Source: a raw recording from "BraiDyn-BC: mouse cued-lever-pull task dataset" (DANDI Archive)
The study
The collection links wide-field calcium imaging of mouse dorsal cortex to behaviour over 15 sessions of learning to pull a lever for water. The same mice were also imaged at rest and, after training, under anaesthesia during sensory stimulation.

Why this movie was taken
It is a sensory-stimulation session after training. Head-fixed male VG1-GC#51 (VGluT1-Cre::Ai162, 135 days old) is anaesthetised. GCaMP6s in excitatory neurons, seen through the intact skull, reports population calcium activity, not single cells. Olfactory bulbs are at top, visual cortex at bottom, left hemisphere on the left. Left panel: blue-excited fluorescence, fixed contrast. Right panel: blue minus violet dF/F against each pixel's 25th percentile in this clip, -5.1% (black) to +15.9% (white); brighter means more active, and some blood-flow signal may remain on vessels. Clip 0 to 59.4 s, 199 frames, each averaging 9 raw frames (about 0.3 s); excerpt of a longer recording. Right-side stimuli, logged as whisker but type uncertain: 3.9-4.9, 17.5-18.5, 29.1-30.1, 43.0-44.0 and 55.4-56.4 s. The session description lists left-eye light, right whisker-pad vibration and white noise. No behavioural video; spatial scale not recorded.

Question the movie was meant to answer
Does cortical activity change around each stimulus under anaesthesia, where and when, and how does it compare with activity between stimuli?

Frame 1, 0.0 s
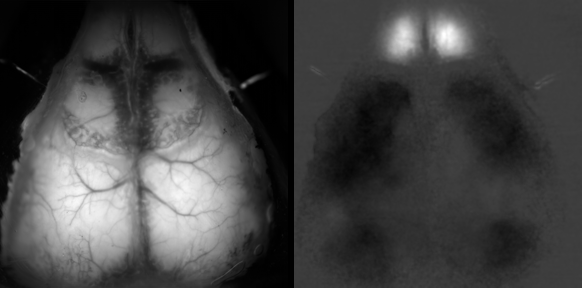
This is the dorsal forebrain of an anaesthetised mouse, seen through intact skull: paired olfactory bulbs in front, then frontal and motor cortex, somatosensory cortex at the sides and visual cortex behind. GCaMP6s in VGluT1-lineage excitatory neurons brightens as calcium enters spiking cells, so each patch sums many cell bodies, dendrites and axons, smoothed over hundreds of milliseconds. Whisker signals normally cross in the brainstem and pass through the thalamus to the opposite barrel cortex, then spread to motor cortex and across the callosum. A right-sided whisker stimulus should therefore engage left barrel cortex first, if the logged type is correct. Anaesthetised cortex also generates its own slow waves, which any evoked response must stand out from.

The first stimulus is still 3.9 s away, so this is spontaneous activity. Both bulbs are strongly active, probably through mitral and tufted cells driven by breathing or ambient odour, though one frame cannot show rhythm. Frontal to lateral sensorimotor cortex, and a posterior visual patch on each side, sit below their own low-activity reference, while midline cortex is near it. This roughly bilateral quiet fits a shared silent (down) phase, with residual blood-flow signal a possible contributor.

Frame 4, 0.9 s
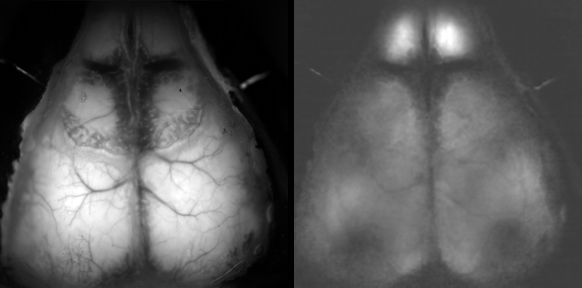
The cortex has left its quiet phase and entered a spontaneous, nearly global active (up) state about 3 s before the first stimulus. Activity appears first along midline cortex and in right posterior-lateral cortex, probably around barrel cortex, with the left counterpart weaker. It then recruits medial frontal cortex and both posterior-lateral regions, and by 0.9 s it reaches the frontal areas that had been most silent. The posterior visual patches rise too but still lag.

This staggered recruitment fits a slow wave, in which recurrent excitation spreads through local, long-range and callosal connections, probably with thalamic support. The wide rise within a second favours neuronal calcium over blood flow, though 0.3 s averaging and GCaMP6s kinetics blur the true origin and speed. The bulbs stay high throughout, so their activity is not locked to this cortical transition. Bilateral lateral activation therefore occurs without a logged stimulus, making it a poor signature of an evoked response by itself.

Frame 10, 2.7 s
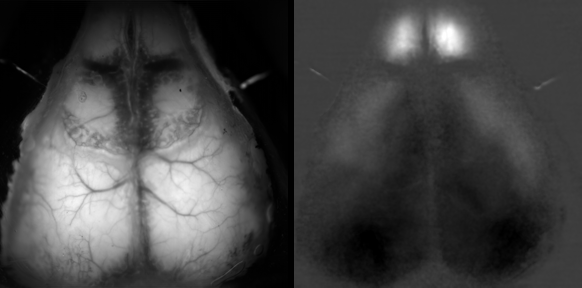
The spontaneous up state is ending, and cortex is returning to a quiet phase in an ordered way, still over a second before the first stimulus. Activity stays high in frontal cortex until about 1.5 s while posterior midline (probably retrosplenial) and visual cortex already decline. By 1.8 s it is concentrated in a bilateral band along frontolateral and lateral sensorimotor cortex, which then fades, leaving only weak remnants by 2.7 s. Medial cortex led the rise and falls early, and frontolateral cortex, among the last recruited, falls last, so the wave probably travels from posteromedial to anterolateral.

Synaptic depression, adaptation currents and inhibition probably end firing; slow GCaMP6s decay means spiking likely stopped earlier than the signal suggests. The midline sinus is darker than cortex during the active phase and slightly brighter now, as expected if the change lies mainly in the tissue rather than the vessels. The bulbs remain high throughout.

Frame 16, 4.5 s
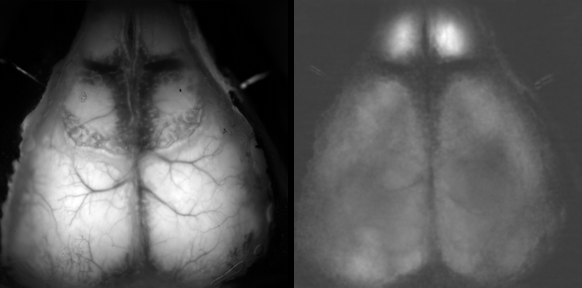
Cortex first sinks into a deeper shared down state, then switches into a nearly global up state close to the first stimulus. Medial frontal, parietal and visual cortex are quietest around 3.6 s. Both frontolateral areas rise modestly in the 3.9 s frame, which averages across about the logged onset, so the rise cannot be placed securely before or after it. They strengthen by 4.2 s as midline and posterior cortex recover, and by 4.5 s most of both hemispheres is active.

Left barrel cortex does not lead: the central-lateral parietal regions lag on both sides, and the strongest late focus is left posterior, probably visual, cortex. Sensory input can trigger up states in anaesthetised cortex, perhaps through widely projecting thalamus, but a spontaneous wave falling here by chance is equally possible until the other trials are compared.

This frontolateral-first order differs from the earlier medial-first wave, so the proposed posteromedial-to-anterolateral route is not fixed. The bulbs again stay high throughout.

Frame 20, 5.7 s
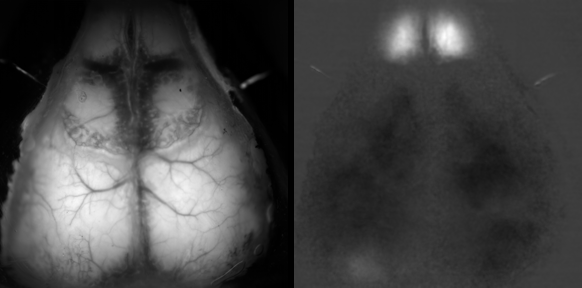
The second up state peaks and then collapses almost everywhere, except in one left posterior patch. Activity is near its maximum at 4.5 to 4.8 s, falls sharply by 5.1 s and reaches a widespread down state by 5.7 s. Frontolateral cortex again fades late, remaining faintly active on both sides at 5.4 s, so late frontolateral activity recurs although the two waves began differently. The fall starts around the logged offset at 4.9 s, but the earlier spontaneous state ended similarly without one, so intrinsic termination is enough to explain it.

The left posterior focus, probably in visual cortex, outlasts the wave and remains above its surroundings at 5.7 s, with no matching right-sided focus. Such lateralisation is a better candidate for an evoked response than the global wave. Its position fits right-eye visual input better than whisker input, but local spontaneous activity could also explain it. Left barrel cortex shows no distinct focus, and the bulbs stay high.

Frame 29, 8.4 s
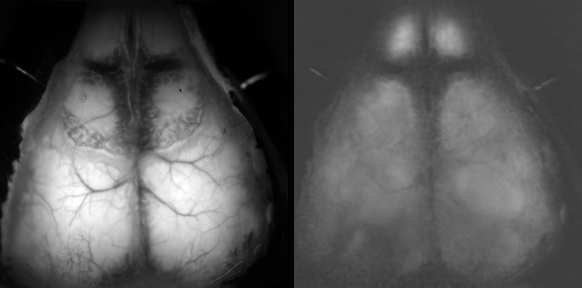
Visual cortex runs its own local active episode while the rest of the cortex falls silent, then a third widespread up state begins with no logged stimulus. From 5.7 to 7.2 s frontal and sensorimotor cortex sink into the deepest down state so far. Meanwhile the left posterior focus, which had nearly faded, grows again from 6.0 s, peaks near 6.3 s (1.4 s after offset) and fades, joined by a much weaker right focus. The delay and partial bilaterality do not exclude an evoked response: in two other mice of this collection, left-eye light raised the opposite visual cortex first and both sides again about 2 s after onset. A late visual rebound is therefore plausible, though one trial cannot separate it from a local slow wave shared through the callosum.

At 7.5 s midline and posterior cortex recover first; by 7.8 s medial frontal and posterior-lateral cortex are active, more on the right, while central sensorimotor cortex lags until about 8.4 s, when left visual cortex is already declining. This resembles the first wave. Up states now recur roughly every 3 to 4 s, so the widespread one near stimulus 1 could still fit the intrinsic rhythm. Bulb activity drifts down gradually, without following the cortical switches.

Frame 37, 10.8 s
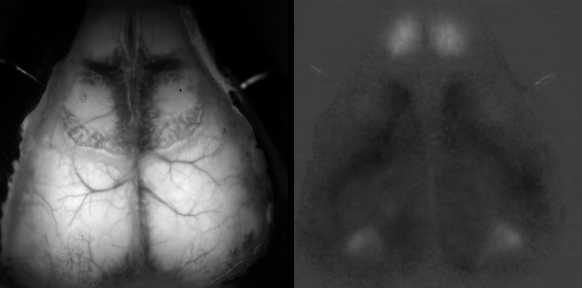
The third up state breaks into regional episodes and ends from front to back, with no logged stimulus since 4.9 s. By 8.7 s activity concentrates in a large right parietal territory, probably somatosensory, and a smaller left medial parietal focus. After a slight dip at 9.0 s, a second pulse reactivates medial frontal, parietal and posterior-lateral cortex at 9.3 to 9.6 s while frontolateral cortex stays low. With it, a compact focus at the anterior edge of left visual cortex is strong by 9.3 s, and its right partner catches up by 9.6 to 9.9 s. By 10.5 s most cortex has fallen silent, most deeply along a band from medial frontal to lateral sensorimotor cortex on each side, while both visual foci fade more slowly.

The left-to-right delay fits callosal spread or a shared drive arriving unequally, probably involving the thalamus. Visual cortex now twice outlasts a widespread wave, once without a preceding stimulus, so lingering alone does not mark an evoked response. This focus, however, is compact and anterior, perhaps in a higher visual area, whereas the one after stimulus 1 lay further back and covered about three times the area, so the two need not share a cause. The late frontolateral shutdown is likewise not a fixed rule. Bulb activity continues its slow decline, still independent of cortical switching.

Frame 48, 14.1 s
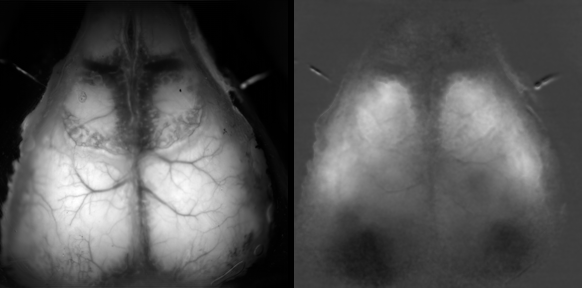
Cortex runs two more spontaneous up states, the second strong and frontolateral-first, with no logged stimulus until 17.5 s. The first recruits frontal and lateral cortex from 11.1 s, as the visual foci fade, peaks across parietal and posterior midline cortex at about 11.7 s, and is largely over by 12.6 s. Posterior cortex sinks further while frontolateral cortex stirs at 12.9 s and becomes strongly active on both sides by 13.5 s. By 14.1 s activity has spread into medial frontal and parietal cortex, but both visual foci remain silent.

This front-to-back order matches the wave near stimulus 1, so frontolateral initiation is not evidence of an evoked response. Visual cortex, barely recruited by the first wave and silent since, may be adapted after its late episode or lack thalamic drive.

The bulbs fall to about their reference level, the right before the left, across both cortical waves. Their drive, perhaps odour or breathing, is therefore waning separately from cortical switching.

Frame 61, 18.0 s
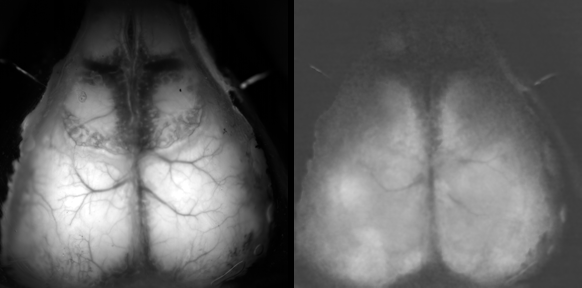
Cortex completes one up state and is already in another when stimulus 2 arrives at 17.5 s. The first fills both hemispheres by 14.7 s, with left visual cortex lagging, then contracts toward right parietal and lateral cortex by 15.9 s. It never falls fully silent: frontolateral cortex restarts from 16.2 s while the right-sided activity is still fading, and by 17.4 s activity reaches posterior midline while both visual foci stay low. The wave's onset is therefore spontaneous.

With the stimulus on, a wave that had begun to ease at 17.4 s rises again. Medial, parietal and posterior cortex strengthen to a peak at 18.0 s, and visual cortex jumps on both sides, most on the left, as frontolateral activity fades. A left lateral focus, probably near barrel cortex, also brightens, but it was visible at 16.8 s and in the previous wave, so at most input amplified it.

The cortex-wide peak comes about 0.5 s after onset, and came 0.6 s after stimulus 1, each time with left visual cortex standing out. The shared latency revives an evoked contribution, although front-to-back spread could produce the same pattern and visual cortex also activates without stimuli. The bulbs now fluctuate near or below reference, the left briefly lowest.

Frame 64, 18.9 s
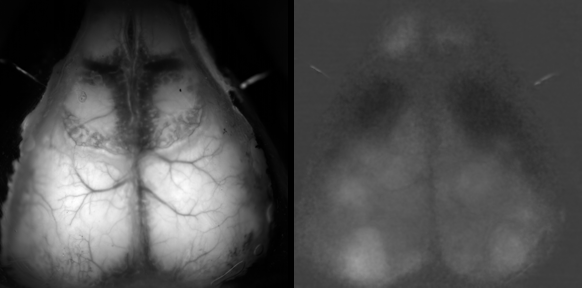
The up state in progress at stimulus 2 ends from front to back, leaving visual cortex as the last strongly active region. Frontolateral cortex is already fading at 18.3 s and falls below its reference on both sides by 18.9 s, while medial frontal and parietal cortex decline more gradually. The left visual focus peaks near 18.3 s and outlasts the wave, as it did after stimulus 1, but now a weaker right focus persists too.

This pairing, and the similar front-to-back ending without a stimulus near 10 s, fit intrinsic wave passage with shared or callosal drive; a sensory contribution to the stronger left side remains possible. The left lateral focus near barrel cortex weakens from 18.0 s, before the 18.5 s offset, so it shows no sustained whisker response.

The bulbs, especially the left, rise as the cortex quiets. Renewed breathing- or odour-related drive is plausible; stimulus-linked arousal would need to recur in later trials.

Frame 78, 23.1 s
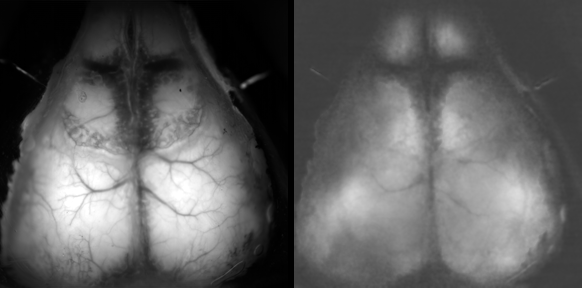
Visual cortex re-activates by itself after stimulus 2, then cortex runs two more widespread up states with no stimulus on. At 19.2 s the visual foci are fading with the rest, but from 19.5 s visual cortex grows again, left more than right, over otherwise quiet cortex, and is strong by 20.1 s, about 1.6 s after offset. Frontolateral cortex restarts at 19.8 s, and the wave fills both hemispheres by 20.4 s. A left-led visual regrowth also followed stimulus 1 by about 1.4 s, so a delayed visual rebound is plausible beside self-generated activity. Frontolateral cortex fades by 21.0 s, leaving medial frontal and both visual foci active, plus a strong left lateral focus, probably near barrel cortex. That focus therefore appears about 2.5 s after stimulus 2 ended, further weakening it as a whisker signature.

After a brief lull at 21.9 s, the second wave is already in medial frontal and parietal cortex by 22.5 s, while frontolateral cortex is still silent, as in the medial-first wave near 0.9 s. By 23.1 s it is strong laterally on both sides, but left visual cortex stays relatively low, consistent with adaptation after its prolonged activity.

Both bulbs strengthen through the lull and the wave. They declined after stimulus 1, so changing breathing or odour drive is likelier than stimulus-linked arousal.

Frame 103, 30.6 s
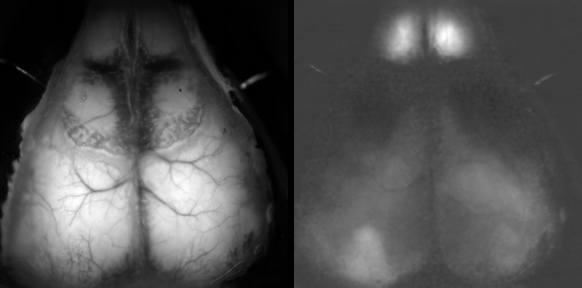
Cortex keeps cycling on its own rhythm, and stimulus 3 (29.1 to 30.1 s) meets a fading up state that then rises again. At 24.3 s frontal and lateral cortex are active around a quiet medial parietal region, and visual cortex brightens unstimulated, slightly more on the left. By 25.5 s this has reversed, with medial frontal, parietal and visual cortex active, most strongly right posterior-laterally. Another front-to-back cycle follows: frontolateral cortex is active at 27.0 s while visual cortex is silent, then parietal foci, probably somatosensory, peak on both sides at 28.2 s, joined at 28.5 s by compact foci at the anterior edge of visual cortex.

This activity is falling at 29.1 s, then both hemispheres brighten again to a peak at 29.7 s, about 0.6 s after onset as in the earlier trials. Left visual cortex gains most, and its activity spreads from the pre-existing anterior spot into posterior tissue that had been only weakly active. Input may thus have recruited further visual cortex, not only amplified an ongoing event. By 30.6 s frontal cortex is silent, while the left visual focus and right parietal cortex persist. Left barrel cortex shows no distinct response, since both barrel regions rise alike.

The bulbs reach strong activity before the stimulus, consistent with independent drive.

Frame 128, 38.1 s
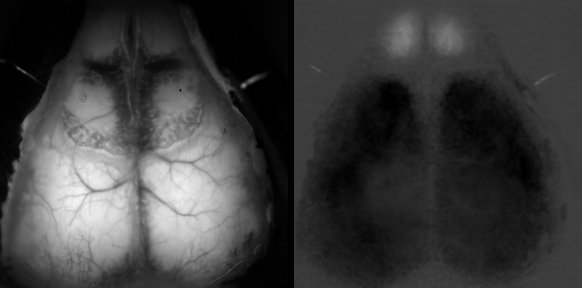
Visual cortex again runs its own active episode while the rest of the cortex falls silent, now after stimulus 3. The left focus dips at 30.9 s, then both foci regrow from 31.2 s; at 31.8 s, 1.7 s after offset, both are strong, left slightly more than right, beside deeply silent frontal and sensorimotor cortex. They persist into a widespread up state at 33.0 s, when the right becomes the stronger; by 34.2 s the left has largely faded, while frontolateral cortex stays active.

After near-silence at 35.4 s, paired parietal foci lead from 35.7 s, and medial frontal, parietal and posterior cortex are active by 36.3 s without frontolateral cortex or distinct visual foci. By 38.1 s both hemispheres are in a deep down state, visual cortex included. Isolated visual activity is therefore not an obligatory end to each wave. Its regrowth about 1.4 to 1.7 s after all three stimuli favours a delayed, left-biased visual response or rebound. In awake mouse V1 a flash likewise evokes a late depolarization, peaking about 0.4 to 2.0 s after onset (PMC4537103). The unstimulated foci near 9 to 10 s, and the weaker rise at 24.3 s, still show that visual cortex can activate by itself.

The bulbs decline gradually across these switches, again independently.

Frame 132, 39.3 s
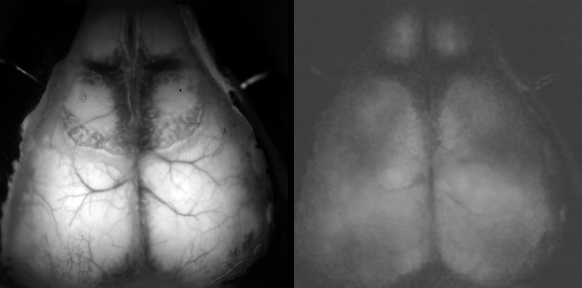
Cortex escapes its deep down state through paired parietal foci, with the next stimulus still almost 4 s away. At 38.4 s, while frontal and lateral cortex are still sinking, a faint focus appears in medial parietal cortex on each side, probably trunk or limb somatosensory or posterior parietal cortex, slightly stronger on the left. Both grow in place by 38.7 s, then activity sweeps into posterior and medial frontal cortex by 39.0 s and reaches frontolateral cortex by 39.3 s. Central-lateral sensorimotor cortex and left visual cortex lag.

The slow local build-up followed by rapid spread fits recurrent excitation crossing a threshold and then recruiting connected areas. Near-simultaneous foci suggest callosal coupling or shared thalamic drive, which 0.3 s frames cannot separate. This is the clearest focal onset so far, and it is unstimulated, so even a compact somatosensory start is not proof of an evoked response.

Both bulbs keep weakening as cortex activates.

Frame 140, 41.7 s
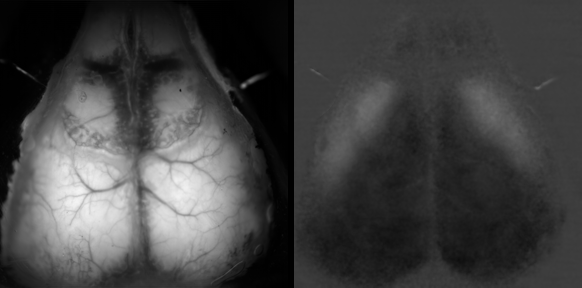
The up state that began in the parietal foci completes a posteromedial-to-anterolateral sweep and collapses in the same order, all before stimulus 4. Parietal and posterior activity is broad at 39.6 s; by 40.2 s it has shifted to lateral and frontal cortex, and by 40.5 s both hemispheres carry a strong frontolateral-to-lateral band while medial and posterior cortex decline. The brightest patch, left lateral cortex probably near barrel cortex, again appears without a stimulus. Both visual foci activate weakly, left more than right, but fade with the wave rather than outlasting it as they did after the earlier stimuli.

By 41.4 s medial and posterior cortex are deeply silent and the bands nearly spent, yet both bands brighten slightly by 41.7 s as the rest sinks further. If this rise continues, frontolateral circuits are probably re-igniting first, perhaps through higher excitability or faster recovery from adaptation, about 1.3 s before stimulus 4.

The bulbs lose their remaining activity and reach about reference.

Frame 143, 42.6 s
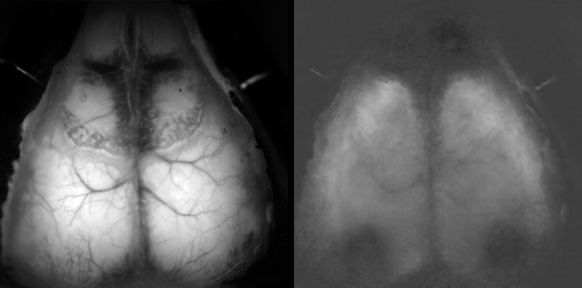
Frontolateral cortex does re-ignite, as suspected at 41.7 s, and launches a front-to-back up state that fills most of both hemispheres before stimulus 4 (43.0 s). At 42.0 s the two bands strengthen in place while visual cortex sinks to the low point of this cycle. By 42.3 s activity has moved into medial frontal and lateral cortex and begun lifting parietal cortex, and by 42.6 s it reaches posterior midline, probably retrosplenial cortex. Both visual foci remain silent islands.

Slow local build-up followed by rapid recruitment again fits recurrent excitation crossing a threshold, here from frontolateral rather than parietal circuits. The wave passes around visual cortex, so distance alone does not set its lag; weaker input from frontal networks or absent thalamic drive are possible reasons.

Stimulus 4 will therefore meet a cortex already active but with visual cortex quiet, much as stimulus 2 did, so later visual recruitment could simply complete this wave. The bulbs fall slightly below reference, the right more clearly.

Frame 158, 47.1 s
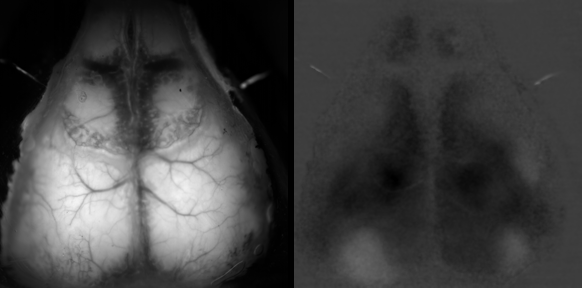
Visual cortex goes from the quietest region to the most active after stimulus 4 (43.0 to 44.0 s), and then outlasts the up state. At 43.2 s the wave fills both hemispheres, including the formerly silent visual areas, with paired parietal peaks. Cortex-wide activity peaks at 43.5 s, again about 0.5 s after onset, and by 43.8 s compact visual foci stand out, left stronger than right, as medial and parietal cortex decline. The frontolateral bands strengthen again until 44.4 s, and with the visual foci remain at 45.0 s over silent central cortex. At 45.6 s a second, posterior-weighted rise brings left visual cortex to the strongest activity noted so far, before most cortex falls silent by 47.1 s.

This late rise, about 1.6 s after offset, repeats those after stimuli 1 to 3 at nearly the same delay, so a visual response with later rebound, probably thalamocortical, is now likelier than coincidence. In two other mice of this collection, left-eye light led in right visual cortex, whereas right whisker-pad vibration gave a broad rise that visual cortex did not lead. The left focus here therefore fits right-eye light better than whisker input, though the light listed for this session is to the left eye, and the stimulus type stays unresolved. Left barrel cortex shows no distinct response, and the bulbs stay low.

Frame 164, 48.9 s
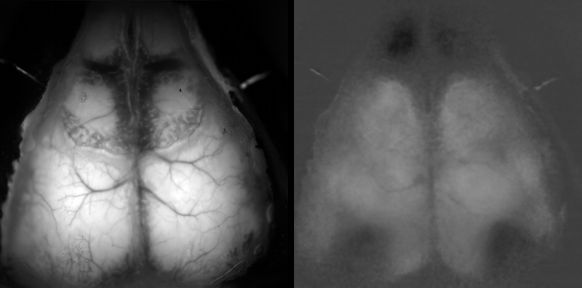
Cortex deepens its down state, then launches a parietal-first up state 4 to 5 s after stimulus 4 ended, with no stimulus on. Frontal and sensorimotor cortex sink to their quietest at 47.7 s while both visual foci fade, the left last. Paired parietal territories, probably somatosensory, begin recovering by 48.0 s and are active by 48.3 s. Medial frontal and posterior midline cortex join by 48.6 s, and by 48.9 s both hemispheres are strongly active.

The parietal areas were already the most silent at 47.1 s, so regions that shut down earlier restart first, whereas visual cortex, the last to stop, stays out, still at or slightly below its reference at 48.9 s. This order fits recovery from adaptation and synaptic depression setting each area's readiness, though visual activity ran straight into the next wave near 19.5 and 33 s, so the rule is not strict. Residual blood-flow signal could deepen the visual dip.

The left bulb falls to its lowest level so far by 48.3 s, while cortex is still silent or just restarting, and recovers slightly as cortex activates. This decline does not follow the cortical wave, again suggesting separate drive.

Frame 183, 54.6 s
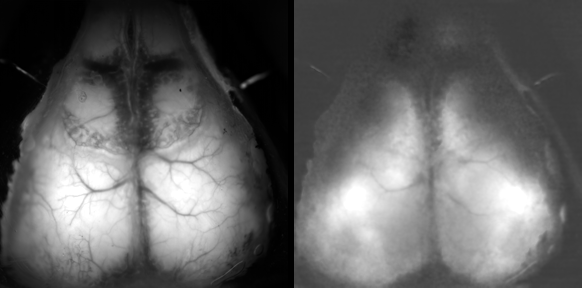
Cortex runs through two more waves, the second building without a stimulus into the strongest lateral parietal activity so far. The parietal-first wave has weakened broadly by 49.8 s. By 50.7 s frontal and lateral cortex are active again on both sides, and by 51.6 s only the frontolateral bands remain above deeply silent visual cortex.

Activity fills both hemispheres again by 52.8 s. By 53.7 s frontolateral cortex is falling toward its reference while medial frontal, parietal and visual cortex are strongly active. After a slight dip at 54.0 s a second pulse follows, and by 54.6 s paired lateral parietal foci, probably in or near barrel cortex, have intensified further. Sustained or repeated firing probably lets calcium accumulate there, supported by recurrent, callosal and thalamic drive.

This comes 0.8 s before stimulus 5, so even strong, compact barrel-region activity needs no whisker input. Visual cortex also switches unstimulated from silence to strong activity, but about equally on both sides and together with the rest of posterior cortex, unlike the left-led regrowth over quiet cortex that followed each stimulus. The right bulb recovers slightly above reference while the left stays low.

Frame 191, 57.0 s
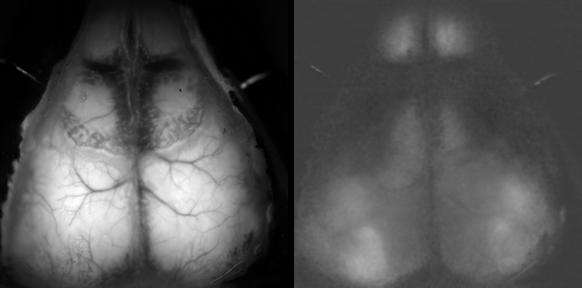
Cortex only partly relaxes, then re-ignites around stimulus 5 (55.4 to 56.4 s), with visual cortex, left more than right, gaining most. The previous wave has about halved by 55.5 s, and frontolateral cortex has been rising since 55.2 s, so the restart precedes the stimulus. Both hemispheres then rise to a peak at 56.1 s, about 0.7 s after onset, when left visual cortex and both barrel regions are all near their maximum. Frontolateral cortex is silent again by 57.0 s, while the left visual focus persists beside weaker right lateral foci.

Left visual enhancement and a cortex-wide peak 0.5 to 0.7 s after onset have now accompanied all five stimuli, a regularity unlikely to arise by chance in so irregular a rhythm. Thalamocortical input, likely visual, probably boosts an ongoing state here rather than starting it; the logged whisker type remains doubtful. The barrel regions rise bilaterally, without left dominance.

Both bulbs have been recovering since about 54 s, before the stimulus, and strengthen steeply from 56.1 s as cortex quiets. Breathing, odour or arousal could contribute, but the early start argues against a purely stimulus-linked cause.

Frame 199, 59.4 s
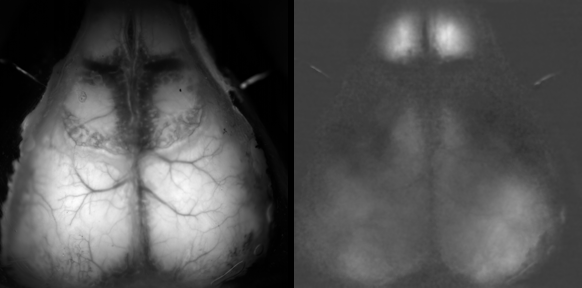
Cortex makes a second, posterior-first up state from the brief lull after stimulus 5, and its peak shifts from left visual to right posterior-lateral cortex. At 57.3 s frontolateral cortex is silent while visual and lateral foci linger. Left visual cortex regrows first at 57.6 s, both sides strengthen by 57.9 s, and by 58.2 s most of both hemispheres is active. By 58.5 s the left focus is fading as right visual and adjoining lateral cortex peak. Frontolateral cortex then shuts down, leaving mainly the right posterior territory by 59.4 s.

Surviving visual activity probably seeds this wave, with callosal or thalamic drive recruiting the right side. A left-led visual regrowth, peaking roughly 1.4 to 1.8 s after offset, has now followed all five stimuli, so a visual rebound is better supported than coincidence with the intrinsic rhythm, though five trials are few. The right-sided peak shows that left dominance is not fixed, and no trial gave a distinct left barrel response.

Both bulbs intensify even as cortex falls silent, again consistent with separate drive.

